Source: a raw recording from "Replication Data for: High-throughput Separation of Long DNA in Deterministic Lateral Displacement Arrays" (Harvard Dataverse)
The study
The authors push purified, stained DNA of different lengths through PDMS micropillar arrays (deterministic lateral displacement), in which each pillar row is slightly shifted so that large objects can be moved sideways relative to the flow. They vary DNA length, concentration and pressure. There are no cells or enzymes; transport is passive.

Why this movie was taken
It is one of a series recording where DNA of one length lies across the array outlet at different pressures and two concentrations. This is 5 kbp DNA at the lower concentration (32.7 µg/mL) and 10 mbar, mean gap speed about 58 µm/s (about 1 pixel per frame), in 5x TE with 3% beta-mercaptoethanol and Pluronic, 22 °C. Sample enters along one side, beside DNA-free buffer. Grey is widefield fluorescence of YOYO-stained DNA; pillars are unstained (pitch about 18 µm, gaps 2.8 µm, row shift 1/50). Flow is inferred to run bottom to top. Single panel, 10x, 1.6 µm/pixel, about 820 µm across; single molecules are not expected to be resolved. 220 consecutive frames, 32.5 ms apart, from 26.41 to 33.52 s of a 60 s recording; flow start unknown. Light smoothing, fixed contrast, gamma 0.7; brightness is not comparable between movies.

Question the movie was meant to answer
How is 5 kbp DNA distributed across the array width at the outlet under these conditions, and is that distribution steady?

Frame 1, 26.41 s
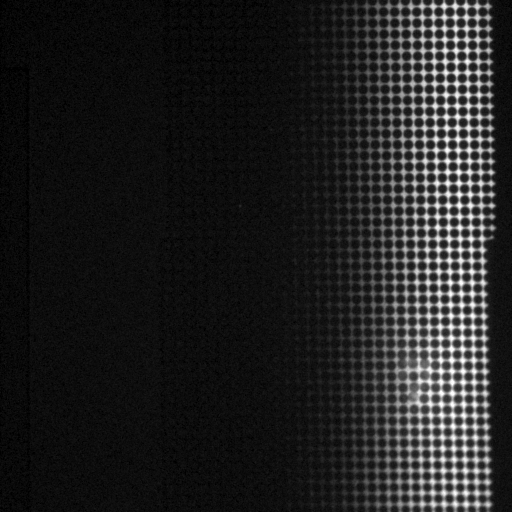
Stained 5 kbp DNA is being carried by pressure-driven flow through the gaps of a pillar array, and at the outlet most of it lies along one side wall. In solution each molecule is a loose coil a few tenths of a micrometre across. Standard deterministic lateral displacement estimates for these gaps and this row shift put the critical diameter near 0.6 µm (formula in PMC7770818). Larger objects are bumped sideways along the tilted columns, whereas smaller ones zigzag with the mean flow, so these coils probably mostly zigzag. Diffusion spreads them, and crowding or stretching could alter their effective size. The experiment asks where the DNA exits and whether that pattern holds.

The array is about 525 µm wide. YOYO signal, reporting local DNA, is strongest within about 100 µm of the wall, falls to half about 150 µm out and to a few percent by roughly 280 µm, so the far half of the array holds almost none. If sample entered along this wall, little net displacement has occurred, and the graded flank fits diffusion plus some dispersion rather than a separate bumped stream. The DNA fills neighbouring gaps smoothly, without obvious bands or clumps. One hazy patch extends over several pillars, either DNA stuck there or DNA solution that has got over or into them. Steadiness cannot be judged from one frame.

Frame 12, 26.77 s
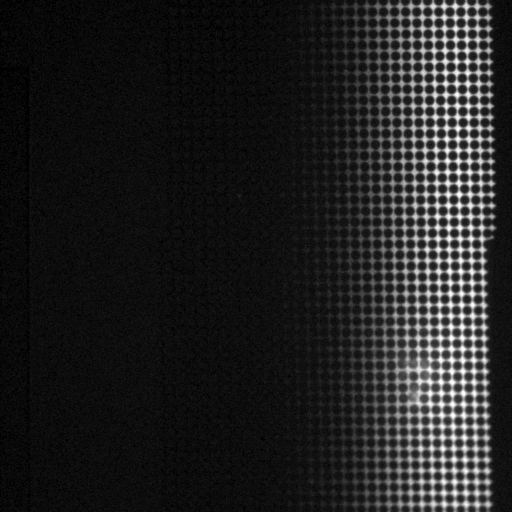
The DNA keeps passing through, yet its distribution across the outlet does not visibly change: the plateau beside the wall, the graded flank and the nearly empty far half all hold. A faint speck in the DNA-poor region, perhaps a small stained aggregate, travels about 16 µm toward the top in 0.36 s, roughly 45 µm/s and quickest partway through. That supports the inferred flow direction and is reasonable beside a 58 µm/s mean gap speed, because fluid slows in the wider spaces between gaps. Its sideways movement is too small to tell bumping from zigzagging.

The speck probably outruns the average fluid, since it rides near mid-stream. For round pillars with these gaps, mean advance should be nearer 20 µm/s, so fluid has moved less than half a row and the gaps have been only partly refilled from just upstream. Unchanged gap signal shows that successive fluid is similarly loaded, but tests steadiness only briefly. The hazy patch stays at the same pillars while the speck moves, so it is tied to that place, with no obvious effect on the surrounding pattern.

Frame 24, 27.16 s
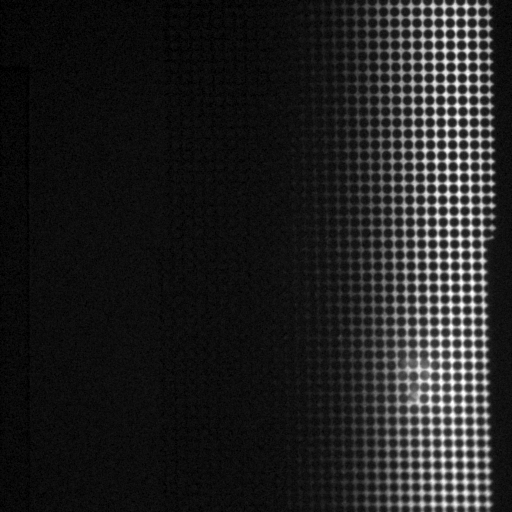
The DNA distribution does not visibly change over this further 0.39 s: the band beside the wall, its graded flank and the DNA-poor far half all hold. At a mean advance near 20 µm/s, fluid moves less than half a pillar row. A free 5 kbp coil, with a diffusion coefficient of perhaps 2 µm²/s, would wander about 1 µm sideways, far less than the 18 µm pitch. The broad flank must therefore have developed upstream, and steadiness here mainly means a uniform supply. The speck dims and nearly stalls, advancing only about 5 µm, so it is probably in slow fluid between rows.

The wall leans inward downstream, then steps back about one pitch, following the tilted columns and restarting their period. Bumping would therefore carry DNA about 16 µm away from this wall across the whole field. The half-height line of the stream instead ends the field within about 1 µm of where it entered, wandering by no more than about 4 µm between. Uneven light leaves a few micrometres of doubt, but the bulk of the DNA is evidently not following the columns. The hazy patch stays put.

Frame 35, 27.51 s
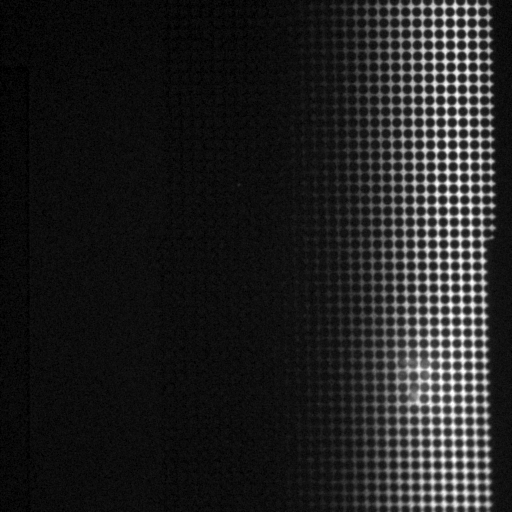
The DNA stream again shows no visible change over these 0.35 s. Across the 1.1 s followed so far, fluid has advanced little more than one pillar row at a mean near 20 µm/s, so the result still shows a uniform supply over a short stretch of stream. The hazy patch has neither moved nor visibly grown.

The width of the flank says something about the journey upstream. If it is a simple diffusive edge with a standard deviation near 60 µm, free diffusion at about 2 µm²/s would need roughly 15 minutes, or some 2 cm of travel at this mean speed. The array length is not given here, but broadening nearer the inlet may contribute, and so may dispersion around the pillars, which in models of such arrays exceeds plain diffusion (PMC7559514).

The speck in the DNA-poor half, about 400 µm from the DNA-side wall, is the same particle as before. It leaves its slow phase and advances about 13 µm downstream, near 36 µm/s, so it had only lingered and was not stuck.

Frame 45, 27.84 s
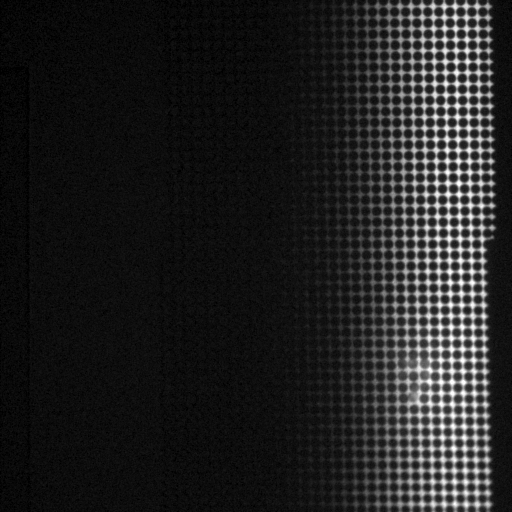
The DNA distribution stays the same for another 0.33 s, but the stream's length offers a better test of steadiness than these short intervals. At a mean advance near 20 µm/s, fluid takes about 40 s to cross the field, so DNA at the downstream end entered view some 40 s before DNA now arriving upstream. The wall-side plateau and flank keep nearly the same width along this distance, suggesting a supply without large swings for that long, although uneven illumination could hide modest ones. Free diffusion over 40 s would add only about 13 µm in quadrature to a 60 µm flank, little more than 1 µm of widening, so none is expected to show.

The particle in the DNA-poor half keeps moving with the flow. It advances about 10 µm downstream, near 31 µm/s, drifting slowly at first and then speeding up toward the end of the interval. It is therefore neither stuck at a pillar nor held in stagnant fluid. The hazy patch is unchanged.

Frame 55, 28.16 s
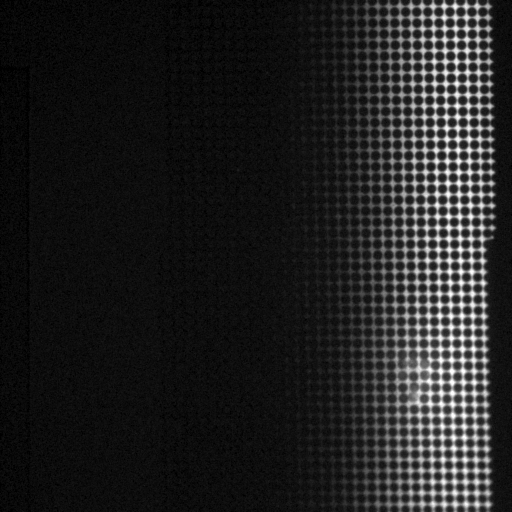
The DNA stream again holds its distribution, with no visible shift of the wall-side plateau or flank over 0.32 s and no change in the hazy patch.

The smooth, unbanded pattern is plausible for this length and concentration. A 5 kbp coil with a radius of gyration near 0.2 µm would begin to overlap its neighbours at roughly 100 µg/mL, so 32.7 µg/mL is probably dilute enough for molecules to move almost independently. Shear beside the pillars could reach about 120 per second if the gap profile is parabolic. Scaling from longer DNA suggests that a coil relaxes within a few milliseconds, several times faster than the flow deforms it, so little stretching is expected. Neither crowding nor stretching is therefore likely to change the effective size much here.

In the DNA-poor half, the probable aggregate, still about 400 µm from the DNA-side wall, passes most of another row. It advances about 14 µm downstream, near 42 µm/s, fast at first and then slowing to a drift, so it keeps pace with its earlier average.

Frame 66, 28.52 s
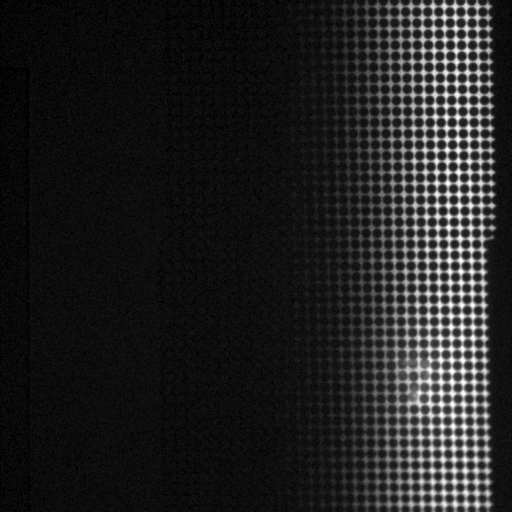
The DNA stream keeps its distribution for another 0.36 s, with the wall-side plateau, flank and hazy patch all unchanged. This again indicates a uniform supply.

The probable aggregate in the DNA-poor half, about 400 µm from the DNA-side wall, moves roughly 17 µm downstream, close to one pillar pitch, with no more than about 2 µm of sideways shift. Its mean of about 47 µm/s matches its first interval. It moves in steps, quicker then slower then quicker, as expected for something accelerating through gaps. Its earlier near-stall was therefore probably a slow phase between rows rather than sticking.

A particle near mid-stream outruns the average fluid, so its speed overstates how fast the DNA as a whole is replaced. Coils spread across each gap also sample the slow fluid beside the pillars, and at a mean near 20 µm/s they need about 0.9 s to pass one row, more than twice as long as the particle.

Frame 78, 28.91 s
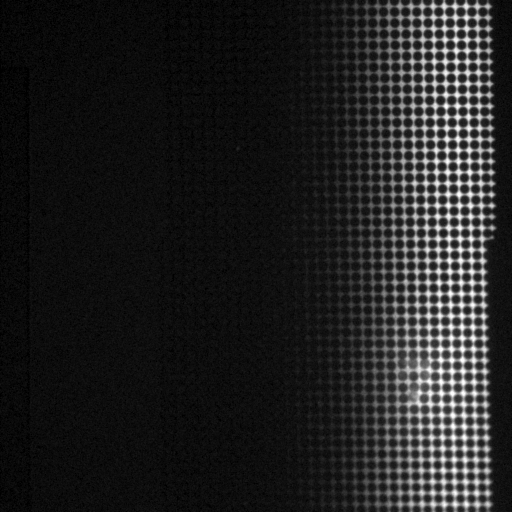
The DNA stream holds its distribution for another 0.39 s: the wall-side plateau, graded flank and hazy patch do not visibly change, so supply still looks uniform.

The probable aggregate in the DNA-poor half now shows its stepped transport more clearly. It advances about 9 µm downstream in the first 0.13 s, near 70 µm/s and briefly close to 100 µm/s, then only about 8 µm over the next 0.26 s, near 30 µm/s. Fluid speeds up where pillars squeeze it and slows where the space widens, so the particle probably shot through a gap and then drifted between rows. The fast phase exceeds the 58 µm/s gap mean, as expected near a gap's centre. It covers about one pitch, with about 1 µm of sideways movement; bumping shifts a particle only 0.36 µm per row, so its mode stays unresolved.

A second, fainter particle enters from upstream near 28.7 s, also about 400 µm from the DNA-side wall.

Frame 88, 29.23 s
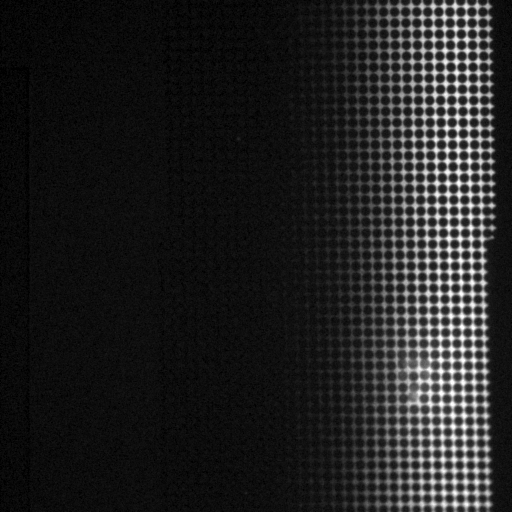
The DNA stream delivers the same distribution for another 0.32 s: the wall-side plateau, graded flank and nearly empty far half do not visibly change, and the hazy patch stays on its pillars. Supply from upstream is still uniform.

The probable aggregate in the DNA-poor half repeats its stepped transport. It advances roughly 11 µm downstream by 29.07 s, near 70 µm/s, and then about 4 to 5 µm over the remaining 0.16 s. It dims during the fast part and brightens as it slows, because motion spreads its weak signal. This repetition supports squeezing through a gap followed by drifting in the wider space. The second, fainter particle follows it from the upstream edge at a similar pace.

Since 28.16 s the first particle has covered about 50 µm, nearly three rows, at a steady mean near 48 µm/s, so local flow looks constant too. Its sideways shift in this interval is about 1 µm or less. Bumping would add only about 1 µm over three rows, so its mode remains unresolved, and an aggregate need not behave like single 5 kbp coils.

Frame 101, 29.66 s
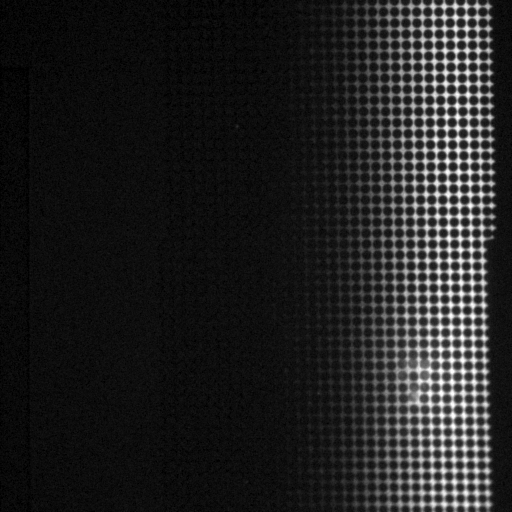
The DNA stream keeps the same distribution over another 0.43 s, with the plateau, flank and hazy patch unchanged, so supply remains uniform.

The probable aggregate in the DNA-poor half makes another stepped advance. It barely moves until 29.30 s, dims while covering about 13 µm by 29.53 s, near 60 µm/s, then slows to roughly 35 µm/s. Its total of about 20 µm, near 46 µm/s, fits the earlier mean, so local flow still looks constant. It shifts about 2 µm away from the DNA-side wall, no more than position error and diffusion would give, so its mode stays unresolved. The fainter particle upstream advances about 17 µm, near 41 µm/s, so the two travel alike.

Diffusion probably matters for single coils here. At about 20 µm/s, a coil takes 0.9 s per row and wanders nearly 2 µm, more than the 0.36 µm row shift. That would blur any sorting at this low pressure.

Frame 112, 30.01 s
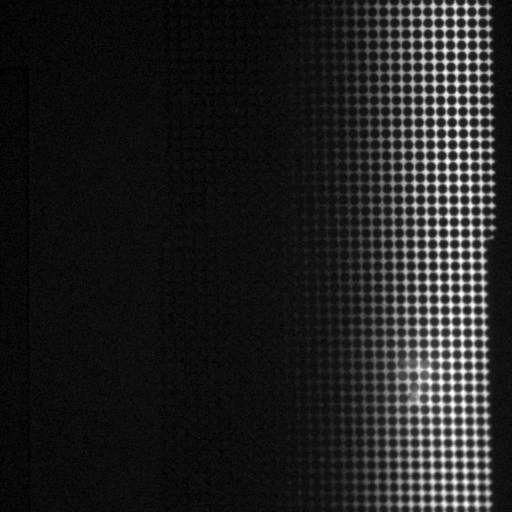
The DNA stream keeps the same distribution over another 0.35 s: the wall-side plateau, graded flank and hazy patch show no visible change. Molecular numbers help explain this smoothness. At 32.7 µg/mL, 5 kbp DNA amounts to about six molecules per cubic micrometre, so each space between pillars in the plateau probably holds thousands. Random arrivals then leave only a faint flicker, about 2 percent in the plateau and 5 percent in the sparser flank, which travels downstream with the flow. The larger flicker where DNA is scarcer fits random molecular numbers, perhaps with some uneven staining; a swing visible by eye would need a real change in supply or flow.

The probable aggregate in the DNA-poor half passes more than one row. It advances about 11 µm by 29.79 s, near 85 µm/s, then about 8 µm by 29.95 s, and is entering the next fast phase, dimmer, at 30.01 s. The total is about 24 µm. Since 28.16 s it has averaged about 51 µm/s, near 0.35 s per row, so local flow looks steady. Five rows of bumping would shift it under 2 µm, so its mode stays unresolved.

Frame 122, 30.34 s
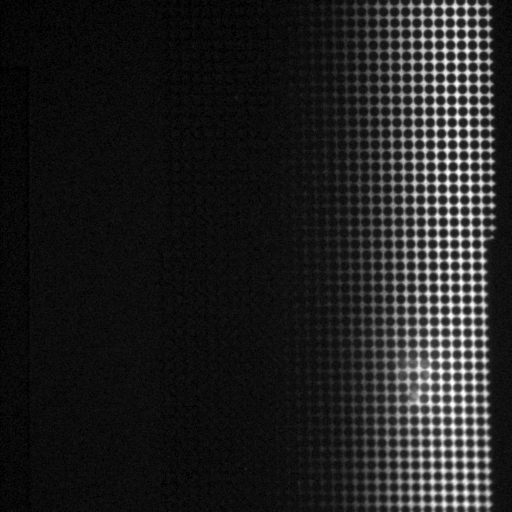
The DNA stream holds the same distribution for another 0.33 s: the wall-side plateau, graded flank and hazy patch show no visible change, so supply and flow still look constant.

The probable aggregate finishes a fast phase by 30.08 s. It then advances about 8 µm by 30.24 s, near 47 µm/s, and another 9 µm by 30.34 s, closer to 95 µm/s, as if drifting across a wide space and shooting through the next gap. Sideways shift stays within error. A weaker speck about 350 µm from the DNA-side wall reaches the downstream edge at a mean near 49 µm/s, so neighbouring lanes flow alike.

The aggregate's place, about 400 µm from the DNA-side wall, well outside the flank and only some 115 µm from the opposite wall, needs explaining. If it exceeds the critical size, bumping by 1/50 could have carried it some 250 µm beyond the plateau over about 12 mm of array; contamination of the buffer is an alternative. Brighter moving spots also occur within the DNA-rich stream, so this position alone cannot show sorting.

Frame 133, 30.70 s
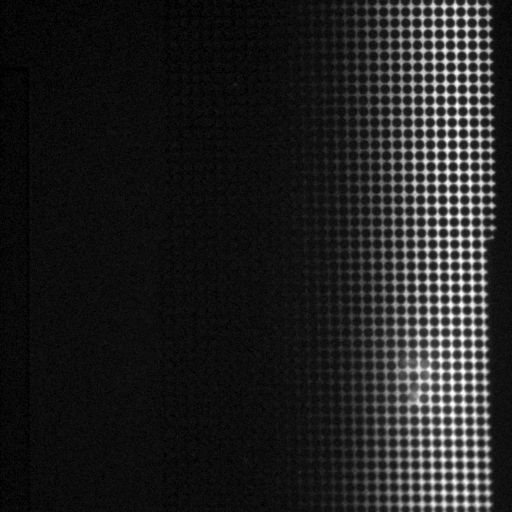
The DNA stream holds its distribution for another 0.36 s: the wall-side plateau, graded flank and hazy patch show no visible change, so supply and flow still look uniform.

The probable aggregate in the DNA-poor half completes another row, and its speed can now be tied to the pillars. It drifts about 8 µm by 30.50 s, near 50 µm/s, then covers about 11 µm by 30.63 s, near 85 µm/s and dimmer, before slowing again. Pillar rows run level across the array, so its place in the row cycle is known: over the rows passed so far it moves near 30 µm/s midway between rows and near 85 µm/s beside a row, where the gap narrows. This fits fluid squeezed between pillars, with the mid-stream peak above the 58 µm/s gap mean.

It shifts about 1 to 2 µm away from the DNA-side wall, no more than position error and diffusion could add to a 0.36 µm bump, so its mode stays unresolved.

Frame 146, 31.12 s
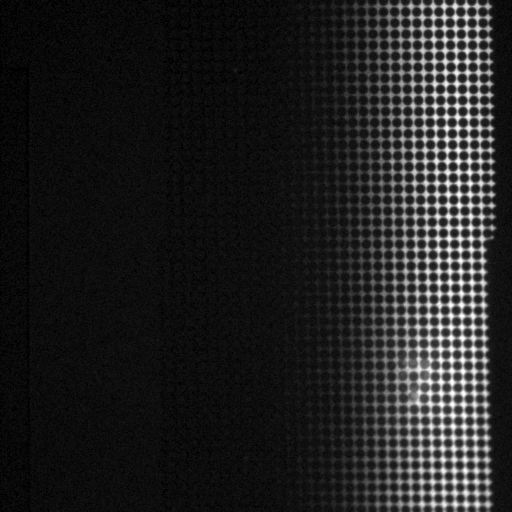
The DNA stream holds its distribution for another 0.42 s: the wall-side plateau, graded flank and hazy patch show no visible change, so supply and flow still look uniform.

The probable aggregate in the DNA-poor half crosses another row in the same rhythm. It hardly moves until 30.76 s, then speeds up and dims around 30.89 s, and is slow again between rows by 30.99 s, roughly 17 µm downstream. It then drifts about 5 µm by 31.12 s. The interval mean, near 54 µm/s, depends on the point in the cycle.

Its sideways position hardly changes here. Compared gap by gap since the start, however, it has moved about 4 to 5 µm away from the DNA-side wall in about 200 µm of travel, as much as the columns lean, so it has kept to one lane. A bumped particle does this, but so does a small one until it crosses a column, about once in 50 rows, so its mode remains unresolved.

The second particle meanwhile slows sharply, to about 10 µm/s. It has probably drifted into slow fluid beside a pillar, floor or lid, or sticks briefly.

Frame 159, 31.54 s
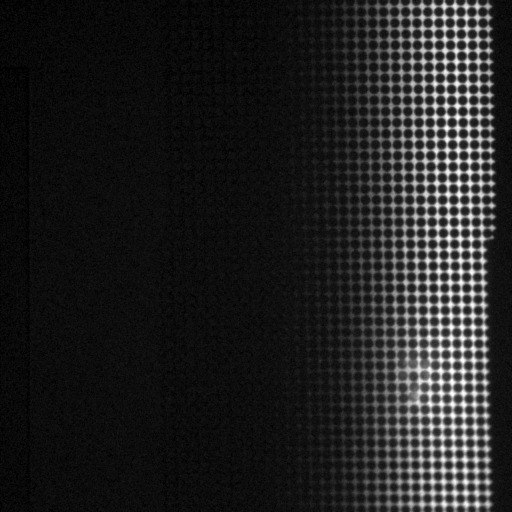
The DNA stream holds its distribution for another 0.42 s, with the wall-side plateau, graded flank and nearly empty far half showing no visible change. At a mean advance near 20 µm/s, the fluid seen at 26.41 s has now moved only about 100 µm, or five to six rows, so replacement by upstream DNA has left the pattern intact over that stretch.

The hazy patch gives a clue to where its DNA sits. Several pillars inside it carry signal where other pillars are dark, so stained DNA lies on, above or inside them. That signal flickers and is renewed within a few tenths of a second, whereas intact pillars stay constant, so much of the DNA there is probably mobile. DNA solution seeping over damaged or poorly sealed pillars explains this better than stuck molecules. The patch has not visibly grown in 5 s.

The probable aggregate in the DNA-poor half moves on by about one and a half rows, roughly 27 µm near 63 µm/s, with fast gap passages near 31.2 and 31.5 s and no measurable sideways shift.

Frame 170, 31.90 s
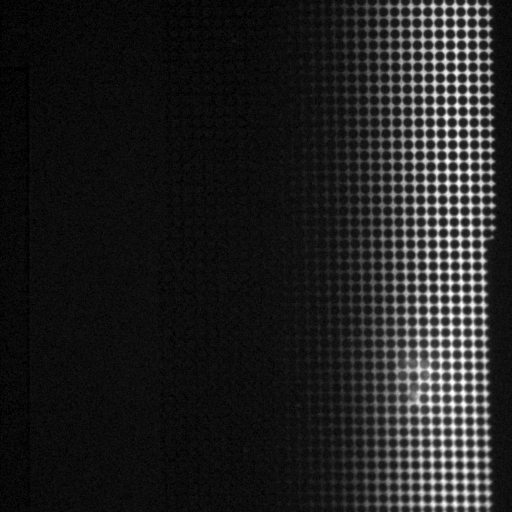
The DNA stream delivers the same distribution for another 0.36 s: the wall-side plateau, graded flank and hazy patch show no visible change, so supply and flow still look uniform.

Within the plateau, the YOYO signal peaks roughly 50 to 70 µm in from the wall and dips in the last few columns beside it, by up to a quarter in the outermost column. A weak outward drift could produce this: if some coils were bumped part of the time, DNA-poor fluid would gradually open along the wall as the columns tilt away from it. Uneven light is an unlikely sole cause, because in a companion recording of the same outlet at 2000 mbar the signal stays full up to the wall. Slow or disturbed flow along the imperfect wall columns remains possible, so sorting is suggested rather than shown.

The probable aggregate in the DNA-poor half moves roughly one more row, about 21 µm or near 58 µm/s. Its sideways shift, under 2 µm, stays within error, so its mode remains unresolved.

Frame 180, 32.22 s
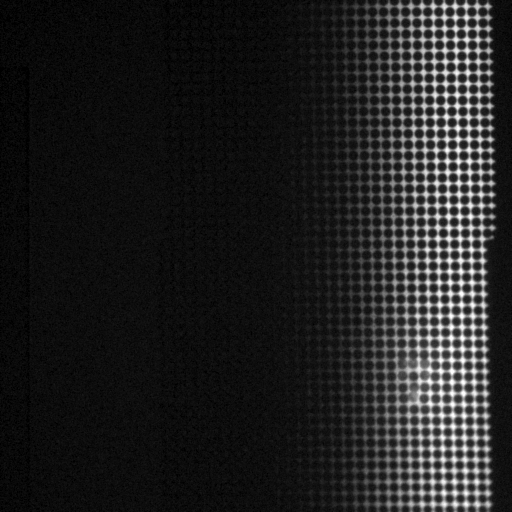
The DNA stream holds its distribution for another 0.32 s: the wall-side plateau, graded flank, nearly empty far half and hazy patch show no visible change, so supply and flow still look uniform.

The lasting YOYO signal also says something about the dye. Plateau and patch have each lost only about 1 percent in 5.8 s, little more than lamp drift could explain. Because both are replenished with fresh DNA, this alone cannot rule out bleaching. Flowing coils spend roughly 40 s crossing the field if they advance near 20 µm/s. The plateau dims by about a fifth toward the downstream end, but it does so equally in a companion recording at twice the speed, which halves the exposure, so uneven light is the likely cause. Bleaching therefore seems modest, perhaps helped by the beta-mercaptoethanol.

The probable aggregate in the DNA-poor half is fainter but still moving. It advances about 14 µm, near 44 µm/s, and lies some 50 µm inside the field at 32.22 s, dimmed by a fast gap passage.

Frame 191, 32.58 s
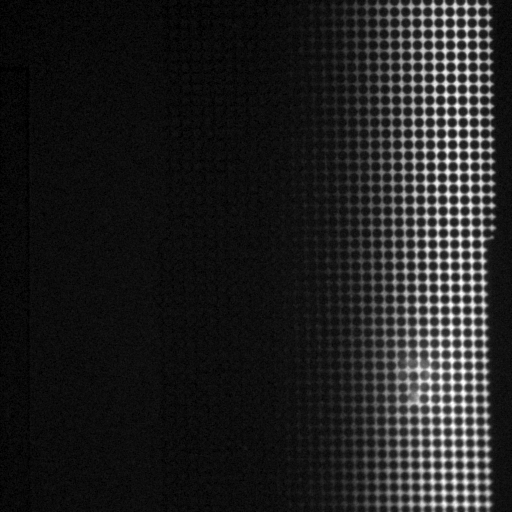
The DNA stream holds its distribution for another 0.36 s: the wall-side plateau, graded flank, nearly empty far half and hazy patch show no visible change, so supply and flow still look uniform.

This calm is informative because DNA solutions can be elastic. In other work, much longer DNA at about four times its overlap concentration formed waves in pillar arrays, which also disturbed sorting (PMC10893274). No such waves or moving bands appear here; the only moving texture is a faint flicker carried along with the flow. A 5 kbp coil probably relaxes in about 2 ms, so it recoils several times faster than the flow deforms it. With little coil overlap as well, the solution probably behaves almost like plain buffer.

The probable aggregate in the DNA-poor half passes through a slow spell between rows, advancing about 9 µm, near 26 µm/s, before speeding up at the end. The second particle, far upstream in the same part of the array, creeps only about 2 µm. The aggregate's mode stays unresolved.

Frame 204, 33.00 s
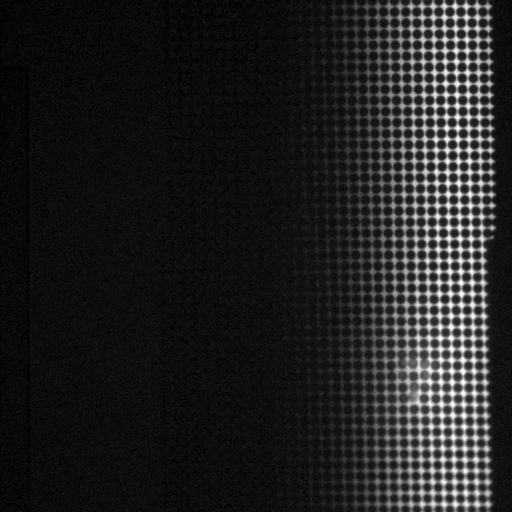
The DNA stream holds its distribution for another 0.42 s: the wall-side plateau, graded flank, nearly empty far half and hazy patch show no visible change, so supply and flow still look uniform.

This steadiness is not equilibrium. Coils in the flank must still diffuse toward the DNA-free buffer, but flow carries them out and brings similarly spread DNA from upstream, so each place keeps its concentration. The half-height line of the flank has stayed within about half a micrometre of its position at the start, although coils themselves must have wandered several micrometres in that time.

The probable aggregate, about 400 µm from the DNA-side wall, is now some 25 µm from the downstream edge of view, having advanced about 16 µm, near 38 µm/s. It is still the particle followed from the start, faint but unbroken in its path. Its mode remains unresolved. The second particle upstream still creeps at only about 6 µm/s.

